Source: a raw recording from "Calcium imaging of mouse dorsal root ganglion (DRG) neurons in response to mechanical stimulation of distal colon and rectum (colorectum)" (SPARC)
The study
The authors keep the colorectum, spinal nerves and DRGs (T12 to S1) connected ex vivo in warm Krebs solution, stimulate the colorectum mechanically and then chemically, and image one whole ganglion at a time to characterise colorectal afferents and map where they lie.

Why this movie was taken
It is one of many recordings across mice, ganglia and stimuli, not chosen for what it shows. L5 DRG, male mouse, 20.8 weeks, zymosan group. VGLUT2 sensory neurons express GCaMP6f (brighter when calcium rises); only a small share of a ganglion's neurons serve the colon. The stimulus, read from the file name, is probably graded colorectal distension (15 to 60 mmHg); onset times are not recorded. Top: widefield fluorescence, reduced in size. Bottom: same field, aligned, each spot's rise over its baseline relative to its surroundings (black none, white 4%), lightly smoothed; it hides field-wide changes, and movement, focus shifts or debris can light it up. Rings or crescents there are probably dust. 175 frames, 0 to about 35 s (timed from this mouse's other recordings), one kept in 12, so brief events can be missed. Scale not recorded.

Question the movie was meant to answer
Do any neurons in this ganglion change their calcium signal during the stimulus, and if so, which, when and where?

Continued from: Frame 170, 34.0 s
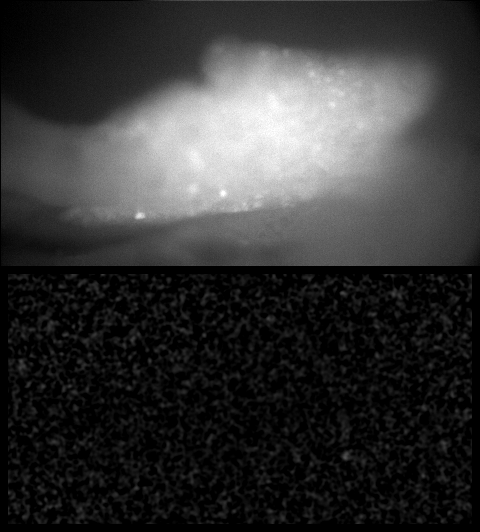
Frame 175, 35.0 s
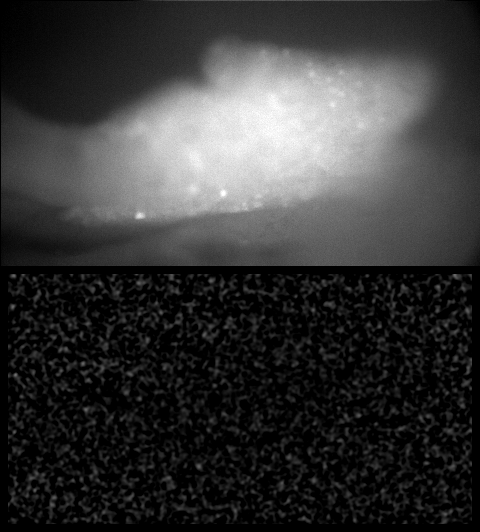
The neuron on the ganglion's lower flank has probably fired again before clearing the calcium from its previous burst. Its signal, fading through 34.0 to 34.2 s, jumps back to about 3% at 34.4 s, stays compact at 34.6 s and dims by 34.8 s. New spikes probably reloaded the soma. By 35.0 s the signal is lost, but noise rises across the whole map in that frame, so part of this abrupt loss may be masking rather than calcium extrusion. The bright marginal somata show no matching rise, which again disfavours shared movement.

Over the recording, this one neuron shows repeated, irregular calcium rises: four small ones in the first 5 s, one at 10.7 s between two silences of about four seconds, then frequent bursts from 15.5 s onward, strongest near 21.9, 29.8 and 31.6 s. The denser second half could be a response to rising pressure or a change in spontaneous firing. A second site beside the somata cluster was faintly raised for the first 10 s, and a tiny inner spot flashed three times. No group is convincingly recruited. Without distension timing, a colonic afferent and a spontaneously active neuron cannot be told apart.

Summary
DRG neurons carry signals from peripheral tissue to the spinal cord. Stretch of the colon wall can open channels in colonic endings; spikes that reach the soma admit calcium through voltage-gated channels, and GCaMP6f brightens until pumps and buffers clear it.

Most of this L5 ganglion stayed quiet relative to its surroundings. One neuron on the lower flank, away from the trunk, brightened and faded repeatedly at a fixed site. It gave brief rises at 0.4, 1.8, 3.8 and 5.0 s, was silent for about four seconds, rose at 10.7 s, was silent again, and from 15.5 s was active every second or two to the end. The largest rises peaked at 21.9 s (nearly 8% over its local baseline before smoothing), 29.8 s (6%) and 31.6 s (5%). Several rises began within 0.2 s and took 0.5 to 1.5 s to fade, the shape of a calcium transient. Two other sites changed weakly: a ring-shaped patch beside the somata cluster, raised about 1% from 1.2 to 9.8 s, and a tiny inner spot that flashed at 1.4, 18.1 and 29.0 s.

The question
The movie answers this partly. One neuron at the lower flank very probably changed its calcium signal, at the times above. Its abrupt rises did not follow the small shifts of the ganglion, and comparison sites of similar brightness showed almost none. The same site also lights up in this mouse's mucosal-shear recording, which makes passing debris or chance movement unlikely. Two weaker candidates exist, and no group was recruited. No resolved soma, including the very bright marginal ones, responded convincingly. Weak or very brief responses, and any field-wide rise, could have been missed.

Whether distension drove the cell is not shown. Its rises are irregular and begin at once, unlike the plateaus of about 5 s that some neurons show in an L6 ganglion of another mouse in this dataset. In earlier work with a similar preparation only 7 of 791 colorectal afferents lay in L5, all responding to noxious distension (PMC6513768). Ongoing firing is therefore at least as likely as a colonic response, though the busier second half would also suit rising pressure.

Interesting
1. The flank neuron fires irregularly in more than one recording. It could be spontaneously active, perhaps through injury in dissection, or a sensitised colonic afferent. Confidence that it is a neuron is high; that it serves the colon, low. Synchronised pressure, repeated steps and colonic retrograde tracing would decide; anaesthetic on the spinal nerve would show whether spikes start in the periphery, as lidocaine did for spontaneous DRG activity in inflamed mice (PMC11017743).

2. Bigger rises fade more slowly: about 0.7 s to halve after 21.9 s, but 0.2 to 0.4 s after small events. Summed spikes leaving more calcium to clear would explain this, as would spiking that tapers off. Confidence is moderate. Spinal nerve shocks of known number and rate, imaged at full speed, would separate these.

3. The patch beside the somata cluster stayed raised for over eight seconds, at times as a ring, while the ganglion held nearly still. A neuron firing slowly with a dim nucleus, or a local focus change, could produce it. Confidence is low, although a similar episode recurs there in the shear recording. A calcium-insensitive reference fluorophore would tell them apart.

